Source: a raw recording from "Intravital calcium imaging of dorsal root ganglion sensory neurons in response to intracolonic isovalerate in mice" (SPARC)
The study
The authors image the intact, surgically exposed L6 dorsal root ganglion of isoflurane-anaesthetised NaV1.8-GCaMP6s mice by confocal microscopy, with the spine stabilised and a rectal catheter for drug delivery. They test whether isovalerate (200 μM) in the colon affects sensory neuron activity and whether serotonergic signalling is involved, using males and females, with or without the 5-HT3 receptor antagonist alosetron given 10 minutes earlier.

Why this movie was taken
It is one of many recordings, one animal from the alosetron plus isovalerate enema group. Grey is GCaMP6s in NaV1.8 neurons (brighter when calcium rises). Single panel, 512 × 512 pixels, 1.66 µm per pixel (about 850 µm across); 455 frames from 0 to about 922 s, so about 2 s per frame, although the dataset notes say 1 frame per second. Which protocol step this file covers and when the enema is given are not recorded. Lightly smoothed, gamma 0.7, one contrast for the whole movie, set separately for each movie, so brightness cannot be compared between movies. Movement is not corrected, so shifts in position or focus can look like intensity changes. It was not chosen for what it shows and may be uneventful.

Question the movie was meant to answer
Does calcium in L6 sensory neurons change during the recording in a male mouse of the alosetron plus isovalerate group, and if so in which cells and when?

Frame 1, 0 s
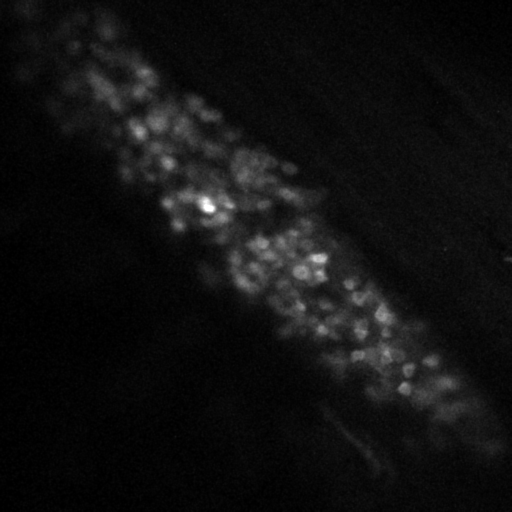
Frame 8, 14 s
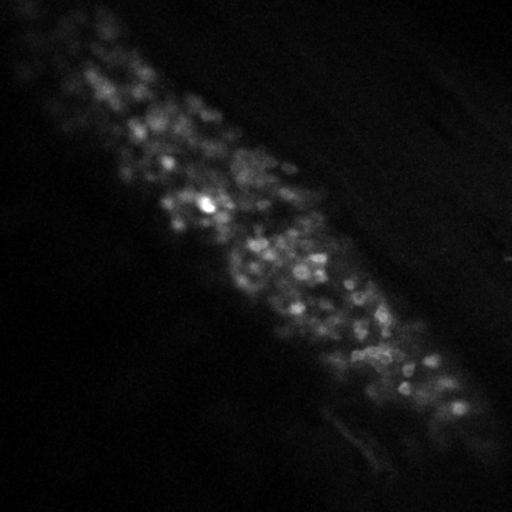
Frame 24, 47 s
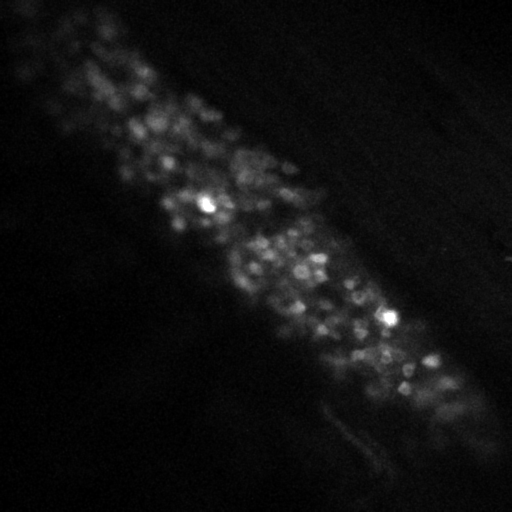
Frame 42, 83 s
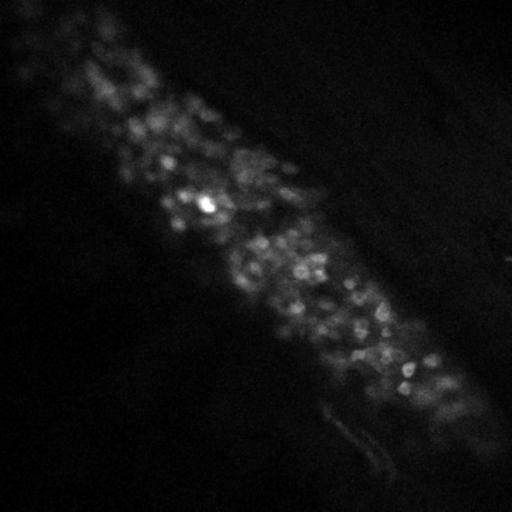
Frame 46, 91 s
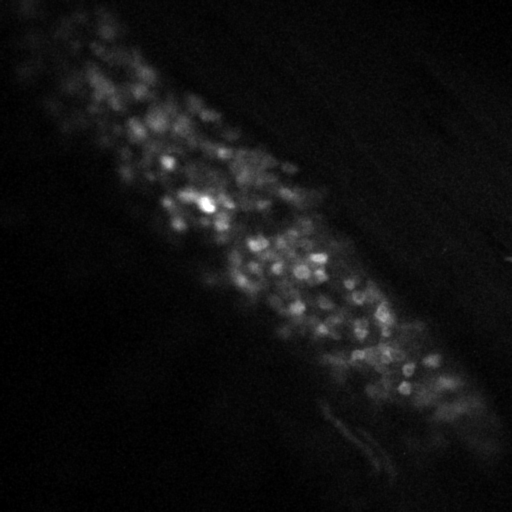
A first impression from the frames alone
Several neurons act as separate slow clocks, each with its own period from about 18 to 100 s, for the whole recording. Seen in frames and earlier notes: single somata brighten repeatedly at cell-specific intervals of about 18, 35, 45, 86 and 100 s. The rhythm is present from the first seconds, and touching cells stay steady. Established: most uninjured nociceptors are silent or fire irregularly, and ectopic pacemaking is linked to injury or inflammation. Inference: different periods in one ganglion argue against a single gut, bladder or breathing rhythm. They suggest cell-intrinsic slow oscillators (calcium stores, pumps, slow conductances), surgery-induced excitability, or separate receptive endings. The background does not predict this.

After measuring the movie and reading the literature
Some sensory neurons pulse on private slow clocks
In the exposed spinal sensory ganglion of one anaesthetised mouse, 12 of 33 repeatedly active neurons lit up at unusually even intervals (five of them strikingly so), each with its own beat between about 30 and 105 seconds, while the other 21 did not show a reliable beat.

What cannot be tested comes first: no nerve block, pressure record or untreated animal exists here, so the cause of the rhythm, and whether it lies in the neuron or its target tissue, is unknown.

What is seen is firm for this animal. Nociceptors are expected to be mostly silent or irregular (established; rat spontaneous firing is described as generally irregular). Here 12 of 33 repeatedly active neurons are more regular than dead-time Poisson trains put through the same detector, and 21 of 33 are not. Five are strikingly regular, at 34.7, 44.7, 50.2, 58.9 and 86.1 s with interval CV 0.08-0.14, below all 4,000 simulated trains each. The intervals are the same without background subtraction, at three thresholds and on unregistered frames. The other seven are moderate and one, (399,334), is fragile. The claimed 18 s clock was not found, and two of the twelve are rhythmic for only part of the recording.

The clocks run independently. Pairwise correlations average zero, periods differ and drift differently, which argues against breathing, one gut or bladder wave, or the microscope. One pair comes close to significance. In three of the five strong clocks timing error builds up from cycle to cycle, as in a self-timed oscillator; in several others it flattens, so an outside pacemaker is not excluded. Bursts do not scale the silence after them, and no ramp precedes them, so two expected marks of an intrinsic burst-and-recover oscillator are absent. Separate rhythmic patches of target tissue fit about as well. Surgery or isoflurane may set the state.

Could processing have made it? The data are a single plane, not a projection, lightly smoothed, 8-bit, gamma 0.7 (inverted before analysis). Smoothing and gamma cannot create even intervals; overlap from neighbours or out-of-focus light would blur regularity. The movie is the whole file and not an excerpt. The time base is the weak point: the record says 1 frame per second, the movie about 2 s, so absolute periods could halve.

It is not general. One of five other movies, a female, has 3 of 10 regular cells with 7-10 events; four male movies have 0 of 12. The main clocks, degraded to those movies' length and noise, still pass in 6-11 of 12 cases, so the absence is informative. Neither drug can be implicated.

The nearest paper opened, PMC11017743, images spontaneous activity in the intact ganglion but reports no periods in the passages read; the source paper could not be found. What is left as new is regular, private, slow timing in some neurons of one ganglion, weakly echoed in a second.

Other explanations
1. Independent rhythms at separate receptive endings (bladder, bowel segments, vessels) relayed by spikes: about 35-40%. For: L6 supplies pelvic organs (established); some clocks look grid-like. Against: a single pressure wave would align cells, and they are not aligned.
2. Surgery-, temperature- or isoflurane-induced excitability as the cause of the state (compatible with either site): about 50%. For: acute exposure, strong difference between animals. Not tested.
3. Chance regularity: under 3% for the set; all five best are below 4,000 null trains each and 12/33 survive FDR. Individual weak members, above all (399,334), may be false.
4. Motion, focus, breathing, aliasing: under 3% for the set. Motion correlations run from -0.34 (255,270) and -0.25 (285,310) to 0.15; unregistered traces give the same intervals.
5. Vascular motion as in PMC12140901: under 5%; that produces neighbours firing together, never seen in uninjured ganglia.
6. Isovalerate response: about 5%; most rhythms run from the first minute with no step, but enema time is unknown.

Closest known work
Nearest: PMC11017743 (opened, keyword passages), in vivo GCaMP6s spontaneous DRG activity, 10.2% of control and 31.5% of CFA neurons predicted active; lidocaine on the nerve silences it, so peripheral origin there. Same: repeated spontaneous transients in intact ganglion. What is left as new: regular, cell-specific intervals of tens of seconds; no such analysis in the passages read.
PMC3425771 (opened, passages): rat intracellular, spontaneous firing generally irregular, one short-burst irregular unit; opposite regularity.
PMC12140901 (opened, passages): clustered firing from vascular motion after nerve injury; differs, neighbours co-fire.
PMC6625980 (opened, passages): 14.1% awake vs 4.3% anaesthetised active neurons; no rhythm in passages.
PMC11058805 and PMC6529466, opened by passages: spontaneous activity after nerve injury; no rhythm in passages.
PMC6513768 (no match for rhythm words) and PMC5106201, opened by passages: DRG imaging, no rhythm found.

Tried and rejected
18 s rhythm: not found. Common rhythm or shared drift: not found. Size-dependent recovery: rho 0.28 in a check was caused by event duration and vanished with silent gaps. Peak-prominence detection double-counted plateaus and was replaced by onset hysteresis. 'Four of the five strong clocks accumulate timing error', in my earlier draft, corrected to three. 'Absence in other movies is only low sensitivity', in my earlier draft, rejected by the positive control. Two clocks 20 µm apart as one cell, (270,206) and (280,213): rejected, r=-0.11, 1 of 9 onsets coincident.

